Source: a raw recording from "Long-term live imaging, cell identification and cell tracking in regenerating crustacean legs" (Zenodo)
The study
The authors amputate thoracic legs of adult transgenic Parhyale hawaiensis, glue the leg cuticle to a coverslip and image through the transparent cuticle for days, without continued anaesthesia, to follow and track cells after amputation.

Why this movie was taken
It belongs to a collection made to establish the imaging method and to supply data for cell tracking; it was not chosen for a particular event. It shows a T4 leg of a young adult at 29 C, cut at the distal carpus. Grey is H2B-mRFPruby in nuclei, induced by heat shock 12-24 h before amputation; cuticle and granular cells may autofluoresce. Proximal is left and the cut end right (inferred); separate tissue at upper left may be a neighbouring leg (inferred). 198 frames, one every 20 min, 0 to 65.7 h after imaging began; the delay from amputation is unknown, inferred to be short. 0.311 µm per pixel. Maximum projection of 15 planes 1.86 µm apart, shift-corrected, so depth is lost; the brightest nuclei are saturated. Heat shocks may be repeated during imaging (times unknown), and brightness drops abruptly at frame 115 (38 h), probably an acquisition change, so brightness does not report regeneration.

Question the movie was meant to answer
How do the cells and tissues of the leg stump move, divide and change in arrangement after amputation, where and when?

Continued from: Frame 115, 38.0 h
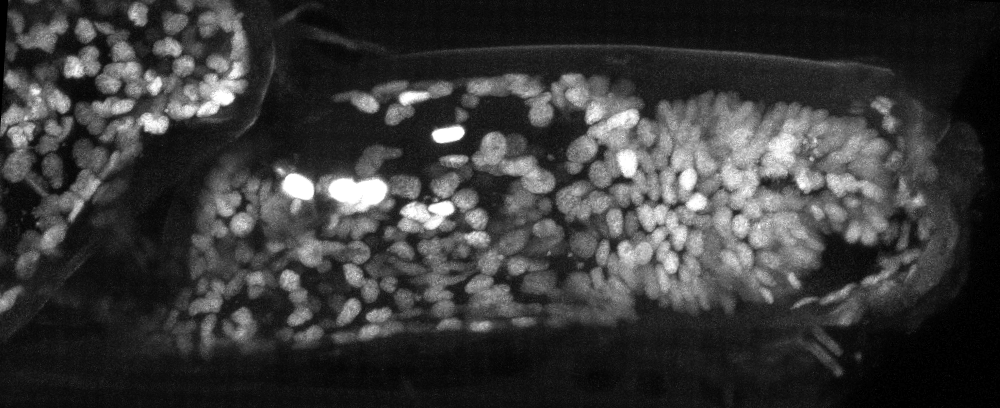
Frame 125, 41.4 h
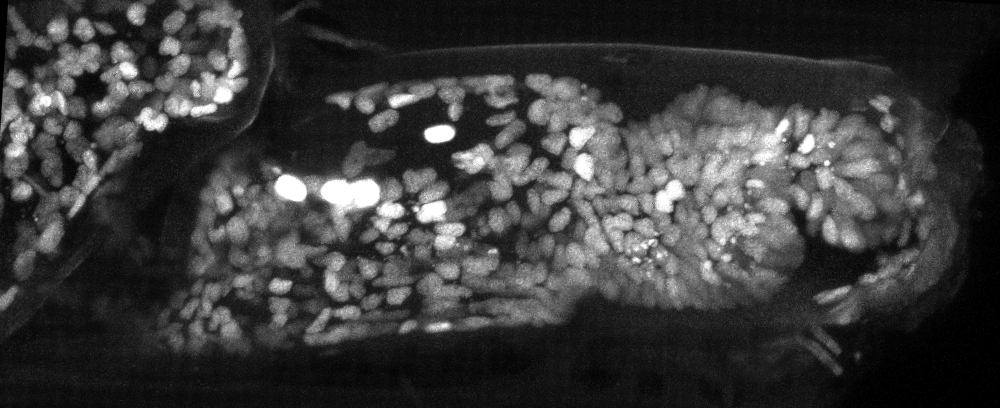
The wound epithelium is starting to fold, probably the first visible patterning of the regenerate. The cavity beneath the clot cuts about 12 µm deeper into the columnar zone, clearly by 39.7 h, and separates a distal lobe, whose long nuclei fan around a centre, from a broader proximal one. It may be an early joint, or simply buckling of a dividing sheet trapped in a rigid cuticle.

The columnar zone also spreads roughly 8-12 µm toward the body along both flanks, and a shallow notch marks its junction with the stump by 41.4 h. Proximal displacement resumes: a bright nucleus behind the epithelium moves about 13 µm, while the most proximal ones move only 2-3 µm. The tip does not advance.

The sheet keeps dividing. In its lower flank, one nucleus at 38.7 h becomes two facing bars about 6 µm apart at 39.0 h, and at 40.0 h two bars about 5 µm apart sit at the outer face, fitting anaphase that adds both daughters to the sheet. A mid-stump nucleus turns jagged at 41.0-41.4 h, but two overlapping nuclei explain it as well as prometaphase.

Clusters of compact bodies appear in the proximal lobe from 40.4-40.7 h, probably dying cells or granule-laden haemocytes.

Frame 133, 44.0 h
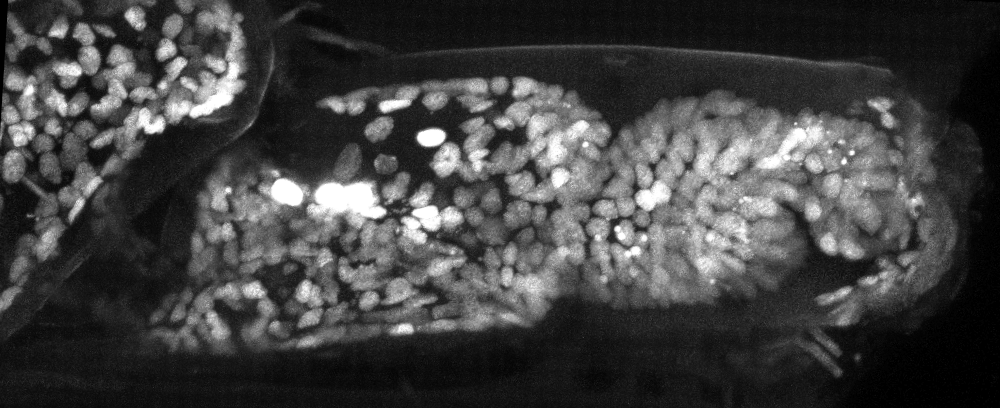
The wound epithelium is extending and tightening into a single palisade, set off from the older stump by a developing waist. By 43-44 h its long nuclei fan around the centre of the distal mass. The tissue also pinches inward at its upper proximal border, clearest by 43.7 h, and the lower indentation shifts about 8 µm toward the body. This could be an early segment boundary, or buckling as epidermis detaches and crowds inside fixed cuticle. The distal fold persists as a narrower cleft, as if the lobes are pressing together.

Just behind the waist, evenly spaced round nuclei fill a sparse area from 42.7 h, probably epidermis spreading or shifting into view. Retraction stays graded: a large mid-stump nucleus moves about 9 µm proximally, the most proximal bright ones about 1-2 µm. That nucleus, jagged at 41.4 h, is a single smooth oval by 42.7 h, which confirms overlap or deformation rather than division. Nearer the waist, a compact bar at 41.7 h may belong to an anaphase, with daughters unassigned. The tip does not advance.

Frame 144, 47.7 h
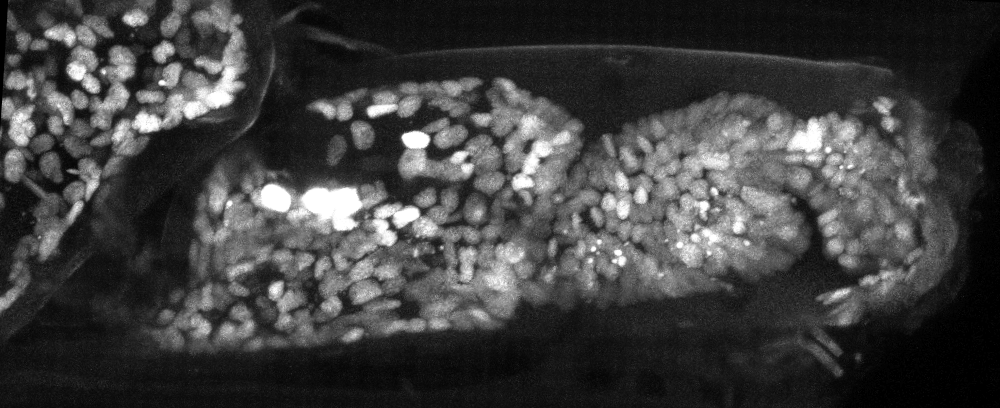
The regenerate is lengthening inside the fixed cuticle, mainly because its boundary with the older stump shifts toward the body. The waist moves about 8 µm proximally on its upper side and 11 µm below, while the distal fold stays put or shifts slightly distally. The palisade between them therefore gains roughly 10 µm. Tall nuclei now line the upper notch, so neighbouring epidermis is probably being recruited, with division contributing.

Division is plain in both lobes. In the distal lobe, an oval nucleus facing the cleft at 45.4 h becomes two bars about 5 µm apart at 45.7 h and two nuclei that persist to 46.4 h. At 45.7 h a condensed nucleus in the proximal lobe likewise splits into bars about 8 µm apart, and another pair lies beside the bridge between the lobes.

Behind the waist, retraction now seems to include epidermis: a bright lower-margin nucleus shifts about 15 µm proximally, whereas the most proximal bright nuclei move 3-5 µm. Epidermis is probably withdrawing from old cuticle, as in other Parhyale legs (PMC5079749).

From about 46 h, nuclei in the haemolymph channel align into a strand, and bright ones form a row along the stump's shoulder, perhaps tensioned muscle or connective tissue.

The distal cleft reopens, so its lobes are not fusing. Compact bodies persist; the tip does not advance.

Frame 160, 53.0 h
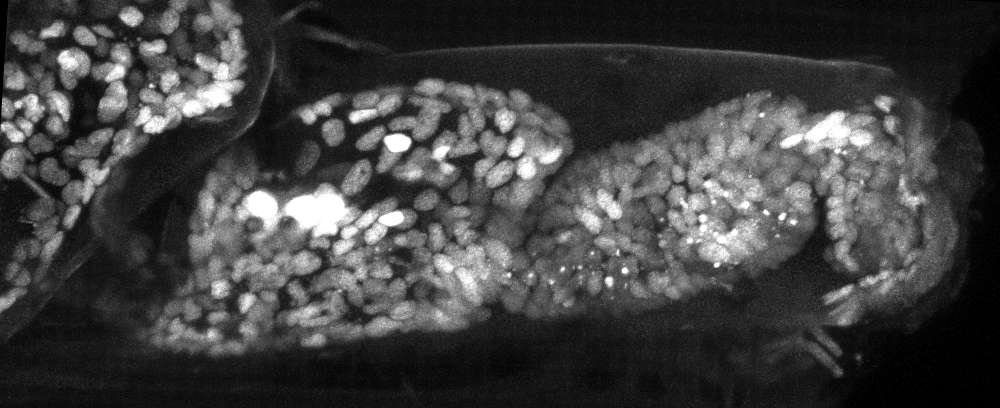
The regenerate keeps lengthening inside the fixed cuticle, while a deep constriction separates it from the carpus stump. The waist's lower side moves about 9 µm toward the body, and the crest of the upper palisade moves roughly 7 µm distally. Its flank changes from a bulge to a long slope as the mass becomes wedge-shaped. The stump's distal shoulder rounds off under a smooth epidermal edge, strengthening the case for a forming joint, though detachment and crowding could shape it too.

Retraction is now less graded: mid-stump and most proximal bright nuclei all move about 4-6 µm, so the stump is probably being drawn back more as a unit.

A cell in the stump itself divides: beside the haemolymph space, a rounded nucleus at 48.7 h becomes two parallel bars at 49.0 h and two nuclei lying side by side from 49.4 h. Old tissue behind the waist is therefore still proliferating, whichever layer this cell belongs to. Upright nuclei near the waist persist together from 47.7 to 48.7 h, so they are unlikely to be anaphase.

Between 50.4 and 51.4 h, bright nuclei bridging the two distal lobes stretch from a compact cluster into a strand, perhaps tensioned tendon or connective tissue. Compact bodies persist in the regenerate, and the tip does not advance.

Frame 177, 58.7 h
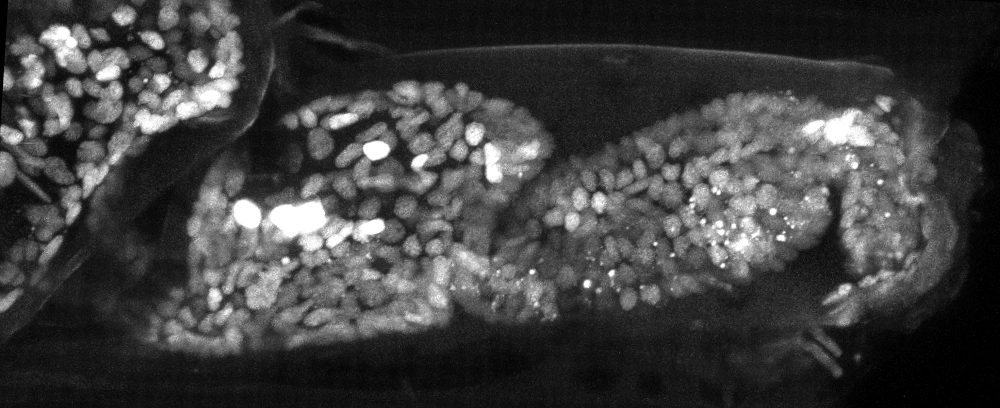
The regenerate keeps lengthening inside the fixed cuticle as it separates from the retreating carpus stump. The waist's lower side moves about 8-11 µm toward the body, and the proximal lobe's end pushes about 4 µm distally against the cleft. Stump nuclei and its rounded shoulder retreat about 5-7 µm, so retraction as a unit explains much of the waist's movement but probably not all; epidermis may also be folding in or being recruited there.

From about 56 h, the regenerate's upper flank resolves from blurred crowding into an outer row of nuclei with rounder ones beneath. Epidermis may be separating from internal, perhaps mesodermal, cells as the tissue elongates, though a shift in depth could expose the same arrangement.

A cell divides inside the proximal stump: just below the large bright nuclei, a chromatin plate in a dark halo at 56.4 h becomes two compact bodies about 11 µm apart at 56.7 h, with two nuclei there at 57.0 h. The bright shoulder nuclei, by contrast, line up into a bar by approach and overlap. In the crowded regenerate I can follow no mitosis.

The bright strand bridging the lobes bunches up by 58.7 h, which weakens my suggestion of sustained tension. Compact bodies persist, and the tip does not advance.

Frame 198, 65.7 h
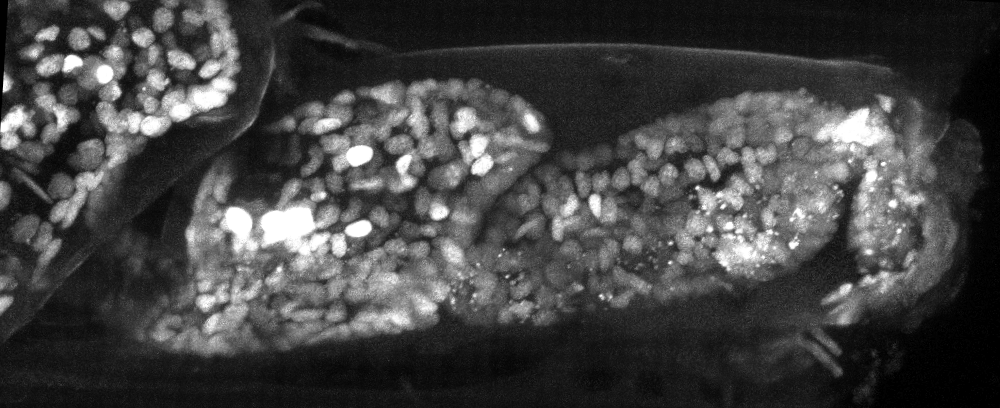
Segmentation-like folding of the regenerate is becoming sharper, while its lengthening slows. The boundary with the carpus stump is now a deep oblique fold: the stump's shoulder narrows into an overhanging lip lined by smooth epidermis, and the regenerate's proximal end sits beneath it. A forming joint fits best, but buckling within fixed cuticle remains possible.

The waist's lower side moves only about 4 µm toward the body. Bright stump nuclei retract 3-6 µm while the shoulder tip moves only about 2 µm, so the stump is no longer withdrawing as a unit. The proximal lobe pushes about 5 µm distally, narrowing the distal cleft.

A row of rounded nuclei beneath the regenerate's outer layer becomes more distinct, with darker space below, supporting separation of epidermis from internal tissue. Compact bodies become more evident in the distal lobe, suggesting continuing death, clearance or haemocyte entry.

The stump still divides: at the proximal end of its haemolymph space, one nucleus at 59.7 h becomes two parallel bars at 60.0 h that move to about 8 µm apart by 60.4 h. I can follow no mitosis in the crowded regenerate itself, and the tip never advances.

In the probable neighbouring leg, interior cells rearrange, probably as haemocytes circulate, while marginal epidermis stays in place.

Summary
A *Parhyale* leg stump heals and rebuilds inside its rigid cuticle, which fixes the space available. Haemocytes, perhaps with advancing epidermis, packed the wound within about 4 h, while presumed epidermis moved distally until at least 11.7 h, fastest in the mid-distal carpus and slowing into the packed cap. Internal tissue moved the other way, slowly at first and then in pulses at 20-26 h. From 15.7 h the plug loosened. A nuclear layer separated from the clot from about 21 h and resolved at 25-28 h into a columnar wound epithelium, so closure was probably complete by then, though nuclei alone cannot prove it. The first division that can be followed came at 28.0-28.7 h, and several more followed from 31 h. From 32-34 h cells behind the epithelium shifted toward the body. A distal cleft formed by 39.7 h and a distinct waist by 43-44 h. The waist's lower side then moved a further 35-40 µm proximally by 65.7 h, lengthening the regenerate without tip advance. By the end it was a folded, layered mass beneath the stump's overhanging shoulder. Joint formation is likely but unproven.

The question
The movie answers this partly. Movement and rearrangement are clear: distal flow strongest at 4.7-11.7 h, epithelial organisation at 21-28 h, then proximal displacement and folding from 32-65.7 h. A second recorded leg shows the same order, distal flow first and proximal flow later. Division is clear in kind but not in number. Cells can be followed through mitosis in the proximal stump (28.0-28.7 h), behind the wound epithelium (30.7-31.3, 36.7-37.7 h), within it or at its inner edge (33.0-33.7, 34.7-35.4, 37.7-38.0 h), in the folded regenerate (45.4-46.4 h), and in the stump again at 49.0, 56.4-57.0 and 60.0 h. I found none before 28 h, which supports a migration-first, proliferation-later order, as reported in other legs (PMC5079749). Lost depth, 20 min intervals and crowded nuclei prevent division counts, cell identification and lineage assignment, and may hide early divisions and late ones in the regenerate.

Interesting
1. Internal tissue recoils in discrete, graded pulses (19.7-20.3, 22.3-22.7, 23.3-24.3 and 25-26 h) while lower-margin epidermis hardly moves. In the first, two touching nuclei part in opposite directions, which favours an attachment tearing, though muscle may also contract. The movement is certain, its cause is not. Muscle and tendon reporters, calcium imaging or laser severing could separate these explanations.

2. The regenerate lengthens by moving its proximal boundary toward the body, not by outgrowth. Stump withdrawal, epidermal recruitment and division may all make room for new segments; other legs also detach from the cuticle, retract and fold (PMC5079749). I am confident of the geometry and unsure of the mechanism. Membrane-labelled lineage tracing and blocked proliferation would test it; joint-gene expression, such as Notch targets, could show whether the waist and cleft are joints or buckles.

3. Compact bodies recur in the plug and become prominent in the regenerate, especially distally by 65.7 h. They may be dying cells, engulfed debris or autofluorescent granules, perhaps linked to tissue sculpting. Their presence is clear, their identity open. Caspase or TUNEL staining, a haemocyte marker and imaging without H2B-mRFPruby would distinguish them.

